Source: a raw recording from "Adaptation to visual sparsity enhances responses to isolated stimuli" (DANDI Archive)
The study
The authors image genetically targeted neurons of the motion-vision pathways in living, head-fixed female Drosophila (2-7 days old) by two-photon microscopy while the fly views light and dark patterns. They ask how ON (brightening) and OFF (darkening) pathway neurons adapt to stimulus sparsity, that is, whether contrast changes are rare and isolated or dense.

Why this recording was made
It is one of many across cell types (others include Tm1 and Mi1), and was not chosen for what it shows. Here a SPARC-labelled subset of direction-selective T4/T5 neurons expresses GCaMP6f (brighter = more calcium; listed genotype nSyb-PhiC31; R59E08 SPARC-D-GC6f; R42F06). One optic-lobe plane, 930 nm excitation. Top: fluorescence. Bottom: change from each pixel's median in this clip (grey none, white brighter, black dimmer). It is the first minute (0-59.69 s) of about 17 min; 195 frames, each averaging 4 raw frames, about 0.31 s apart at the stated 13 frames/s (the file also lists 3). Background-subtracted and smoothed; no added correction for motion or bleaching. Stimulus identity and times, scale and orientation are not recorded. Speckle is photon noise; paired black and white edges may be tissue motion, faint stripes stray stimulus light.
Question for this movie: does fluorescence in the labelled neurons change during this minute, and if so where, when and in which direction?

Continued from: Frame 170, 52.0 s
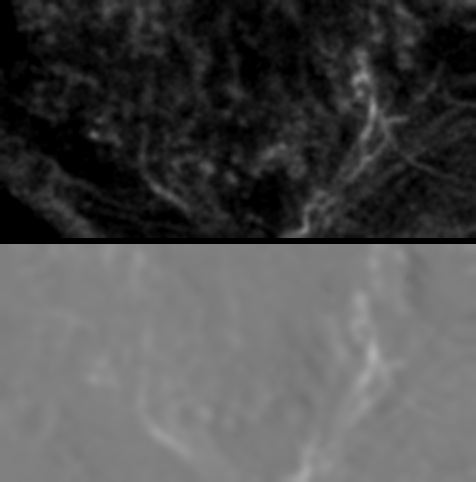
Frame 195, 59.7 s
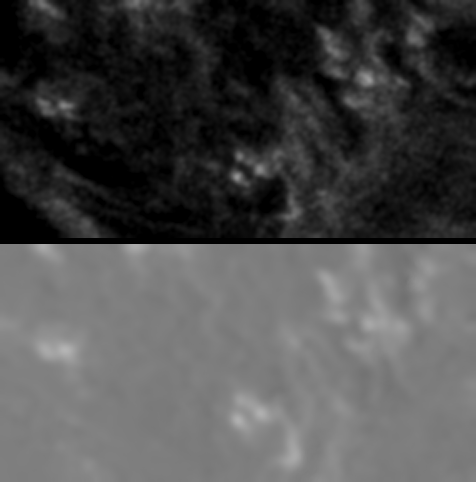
Calcium probably rises again in separate T4/T5 arbors as the minute ends, after a quiet spell. The forked neurites blur and fade from 53.2 s, and most of the plane is near its median by 57.2 s. Only a small group of puncta toward the edge band rises briefly, at 56.0 s.

By 58.5-58.8 s the boutons beside the pocket are intensely bright, at the place that was active at 10.2 and 33.8 s. A bent neurite, a thin process along the gap and a much brighter edge band appear with them. The edge band's fine pattern also changes here, so refocusing contributes. Swellings beyond the cleft then peak at 59.1-59.4 s. By 59.7 s the boutons have dimmed in place, consistent with calcium clearance, while a bouton pair at the far tissue margin is just brightening, where the outward activity ended at 36.3 s. That order suggests another outward sweep, but the clip ends before it is complete.

Over the minute, labelled neurons show brief, staggered rises and returns toward rest. Activity sweeps toward and past the pocket near 11-15 and 24-26 s, and away from the cleft near 33-36 and 46-48 s. Small movements accompany several bouts and confuse single structures, and none can be tied to a stimulus.

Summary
T4 and T5 neurons turn ON and OFF contrast signals into direction-selective responses [PMC5582866]. Preferred motion depolarises them, calcium enters, and GCaMP6f brightens quickly and decays more slowly. Here a sparse subset shows mostly low fluorescence with brief local rises, two to ten times the resting level, that fall to half within about 0.3-1.5 s. The rises come in bouts, and in four of them activity crosses the plane in order. From 11.4 to 15.4 s it passes from the far end of the neuropil along the strip beside the edge band to the central cluster, the swellings beyond the cleft and then the fibres. At 23.7-25.5 s it repeats this direction. From 32.9 to 36.3 s it runs the other way, from beyond the cleft through the pocket boutons, tuft and chain to the far end. At 45.8-47.7 s it runs that way again, revealing a branched arbor, a Y-shaped neurite and then distant puncta. One swelling stays intense at 37.2-39.7 s. The pocket boutons brighten again at 58.5 s, with a distant pair rising at 59.7 s. Mi1 and Tm1 recordings of this study contain similar ordered sweeps, so retinotopic responses to moving contrast are likely, but the stimulus is unknown.

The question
Yes. Fluorescence rises transiently and locally in many labelled arbors, in bouts centred near 12-14, 24-25, 34-35, 46-47 and 58-59 s, and then returns toward the median. I saw no convincing sustained fall in an arbor; the edge band is about 12% below its median from 25 to 32 s, which may reflect depth. Calcium is the best explanation for the four sweeps, because the gains are one-sided, the order is consistent, and tissue away from the active arbors largely keeps its pattern. The 46 s bout begins before any shift of the tissue is detectable, then coincides with a sideways jump of about 2% of the field width. Movement adds most doubt in the first second, at 49-52 s and at 58.5 s. Without a calcium-insensitive marker no single structure is certain, and no change can be tied to a stimulus, to T4 rather than T5, or to adaptation.

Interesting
1. Activity crosses the plane in one direction near 12 and 24 s and in the opposite direction near 34 and 46 s. Differently tuned cells may answer opposite motion, and some sites, such as the pocket boutons and the far-end puncta, respond in more than one bout. The order is fairly secure, the cause is not. Mapping receptive fields and direction tuning with logged moving edges would test it.

2. Bouts return about every 11-12 s. A repeating stimulus could explain this, as could fly movement that alters both position and neuronal state. The sweep order favours a stimulus, but five bouts are few. Stimulus logs, behaviour video and a calcium-insensitive reference fluorophore over all 17 minutes would separate these.

3. One swelling stays bright for about 2.5 s from 37.2 s, falls within a second and rises again at 41 s, while most arbors decay within a second. This suggests repeated or continued input to one or a few arbors. Confidence is moderate, since position varied slightly. Faster volumetric imaging with single stimulus pulses, alongside voltage imaging, would test it.

